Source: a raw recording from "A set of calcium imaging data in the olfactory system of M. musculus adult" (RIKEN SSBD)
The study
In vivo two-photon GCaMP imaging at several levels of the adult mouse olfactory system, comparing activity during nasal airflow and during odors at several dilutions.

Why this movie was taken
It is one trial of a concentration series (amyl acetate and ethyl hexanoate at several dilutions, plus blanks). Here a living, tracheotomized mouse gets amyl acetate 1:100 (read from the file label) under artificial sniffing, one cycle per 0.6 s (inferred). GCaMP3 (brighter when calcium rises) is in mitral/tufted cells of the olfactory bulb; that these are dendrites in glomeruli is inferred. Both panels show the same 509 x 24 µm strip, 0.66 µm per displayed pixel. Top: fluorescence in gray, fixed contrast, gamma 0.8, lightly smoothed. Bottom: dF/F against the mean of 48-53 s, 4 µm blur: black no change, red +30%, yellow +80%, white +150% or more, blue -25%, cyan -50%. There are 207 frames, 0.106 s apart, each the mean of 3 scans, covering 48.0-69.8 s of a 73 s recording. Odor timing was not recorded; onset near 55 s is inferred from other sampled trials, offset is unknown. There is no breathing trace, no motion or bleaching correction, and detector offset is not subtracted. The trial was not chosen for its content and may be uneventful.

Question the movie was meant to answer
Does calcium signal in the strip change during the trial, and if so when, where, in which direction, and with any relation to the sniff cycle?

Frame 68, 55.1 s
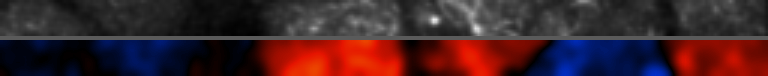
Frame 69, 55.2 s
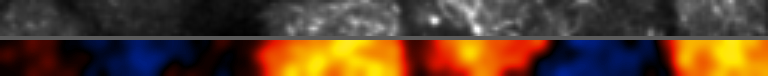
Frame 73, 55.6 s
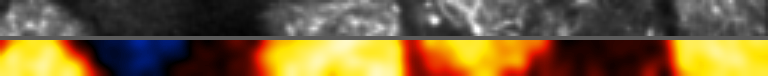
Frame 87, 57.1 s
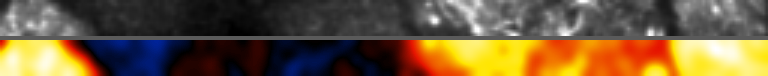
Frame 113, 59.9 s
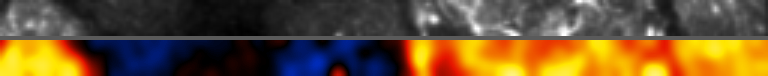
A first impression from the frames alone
An early strong responder shuts off while odor drive continues next door, and loses its airflow rhythm for the rest of the recording. Seen: the central tufts jump at 55.1 s, reach about +100% by 55.6 s, are at baseline by 57.1 s, then sit flat at about -7 to -9% until 69.8 s. The outer glomeruli stay active until about 61-62 s, so odor was probably still present. There is no offset event when the outer glomeruli clear and no recovery over the next 8 s, so the silencing does not simply track odor presence. Known: receptor neurons adapt or enter depolarization block, and periglomerular and short-axon cells inhibit tufts. Inference: the silent state outlasts odor and also removes the resting airflow drive, which points to a lasting change in the receptor axons or lasting inhibition. The notes report the same shut-off in a weaker amyl acetate trial.

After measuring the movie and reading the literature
Strong smell silences one early-responding glomerulus
At the two strongest amyl acetate doses (2 of 2 trials, one mouse), one glomerulus in the smell center fired hard for about a sniff or two, then went quiet while its neighbors kept responding, and did not regain even its normal response to plain airflow before the recording excerpt ended.

The cause of this silence is untested: no receptor-axon signal, odor trace or inhibition block is available, and only two amyl acetate doses could be opened.

What is seen is clear. A mitral/tufted glomerulus in mid-strip bursts to amyl acetate 1:100 (+178% at 55.6 s), crosses baseline by about 57 s and then sits 11-15% below it. Its 1.67 Hz airflow rhythm vanishes: 84 of 84 overlapping three-second windows are at or below 0.74%, against at least 3.06% before odor. The same glomerulus does this at 1:300. That is 2 of 4 odor trials and 0 of 1 blank, in one mouse. Ethyl hexanoate evokes weaker onset transients there, with the rhythm kept during odor. Airflow had not stopped, since neighbors keep or enlarge their rhythm. Odor delivery had probably not stopped either: the left glomerulus stays active until 61.2 s, and the central one shows no clear change then.

Frame averaging, blur, gamma and excerpting could not make it, because neighbors in the same frames keep the rhythm. The fixed baseline and uncorrected bleaching may shape the slow drift, and the excerpt ends at 69.8 s, so later recovery is unknown.

The likeliest account, about even odds, is that receptor neurons adapt or enter depolarization block, removing odor and airflow drive together. Support: the late decay is close to indicator-off rate, and a region suppressed during odor (left2) is released with overshoot at offset while the central one is not. Milder post-odor silence follows in 4 of 10 other sustained strong region-trials.

Several measurements go against it. The other 6 of 10 stay raised with a larger rhythm. The right glomerulus loses most of its rhythm in both ethyl hexanoate trials without any odor burst, so a burst is not required. The central glomerulus is neither earliest nor strongest. A fit from 55.8 s gives a slower decay (0.50-0.55 s). Three regions are still raised at 66-69.8 s in this trial, so odor may linger, and "silence outlasts odor" is not shown. Inhibition inside the glomerulus remains open.

The nearest paper I opened, PMC8059884, already shows that glutamate input to mitral/tufted dendrites adapts more and loses sniff coherence at higher concentration. A review predicts that sensitive receptor neurons signal onset and then fall silent (PMC8369031). Lecoq et al. 2009 looks closer but could not be opened, nor could the probable source paper. What is left as new is narrow: one glomerulus reduced to 5-8% of its airflow rhythm for over 12 s. Receptor-axon imaging here with an odor trace would decide.

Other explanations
1. Inhibition inside the glomerulus (GABA-A/B, presynaptic) or synaptic depression: about 20% as main cause. For: could flatten tufts below baseline. Against: must last over 12 s without ongoing activity there. Untested.
2. Lateral or wider inhibition: about 12%. For: left2 (columns 110-165) is held at -14% with rhythm 6.8 to 1.1 during Aa100; right in both Ehx trials loses rhythm without excitation, lasting past odor; r1, r2 and right remain active after 62 s in Aa trials and could keep inhibiting. Against: left2 is released at odor offset with overshoot (+14%, rhythm 9.2) while central is not. Receptor-level inhibition by odor could equally explain right and left2.
3. Lingering odor holding a sensitive receptor saturated: about 25% as contributor to the late silence (overlaps the main account). For: r1, r2 and right are at +51, +80, +32% at 66-69.8 s in Aa100. So "outlasts odor" is not shown.
4. Mitral/tufted depolarization block: about 5%. Against: calcium would be expected to stay raised, yet it falls below baseline.
5. Imaging or processing artefact: under 3% (averaging 3 scans of 28 Hz leaves about 6 frames per sniff and keeps 1.67 Hz, as neighbors show; blur and gamma are the same throughout; no repeated frames; saturation 0.035%; blank unaffected). A 13% lower F cannot reduce rhythm 10-fold. The fixed 48-53 s baseline and lack of bleaching correction may produce part of the -0.5%/s drift and the exact floor. Pattern correlation baseline to silent is 0.86-0.88, so a small focus change is not excluded.
6. Odor pulse ending near 56 s: under 3%; left ends at 61.2 s and the blank shows a weak shift from about 55.5 to 61.5 s.
7. Airflow stopping: excluded; left2, r1 and r2 keep the rhythm.

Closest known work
Nearest opened: PMC8059884 (Moran et al. 2021, eNeuro): glutamate imaging on mouse M/T dendrites. Input that is sniff-locked and sustained at low concentration often becomes highly adapting at higher concentration; inhalation coherence falls 0.86 to 0.56 over 10-fold; suppressive M/T calcium is nearly always matched by a fall in glutamate. Same: concentration-dependent early decay, loss of sniff coupling, below-baseline signal. Left as new: the airflow rhythm of one glomerulus reduced to 5-8% of baseline for over 12 s, past the end of a neighbor's response; not found in the passages read.
PMC8369031 (review, opened): high concentration leaves only onset spikes in receptor neurons; predicts sensitive neurons signal onset then stay silent.
PMC7198493 (opened): OMP-knockout receptor neurons burst then are silenced, also by mechanical stimulation; differs in genotype.
PMC4585128 (opened): M/T glomerular responses reduced for minutes after 30 s odor, attributed to peripheral adaptation.
PMC4672005 (opened): M/T responses change abruptly after the first sniff.
PMC13066794 (opened): inverted post-odor M/T activity persisting for seconds.
PMC5890244 (opened): stereotyped early burst to the strongest ligand.
NOT opened: Lecoq et al. 2009, "Peripheral adaptation codes for high odor concentration in glomeruli" (PMC6666444, a check, not in collection); from its title probably closer still.

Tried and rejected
Withdrawn from my first version: "post-odor silence is a general aftereffect of strong drive" (only 4 of 10 sustained strong region-trials) and "lose most of their rhythm" (post/baseline 0.24-0.67). Rejected: repeated frames, saturation; whole-field airflow loss; short odor pulse; lateral inhibition that ends with odor (left2 released, central not). Not supported from the first reader: earliest responder, strongest responder, flat at -7 to -9%. Shown too weakly: silence outlasting odor (odor may linger). Aa900 could not be opened; Lecoq 2009 could not be read; all ten searches used and source not found.

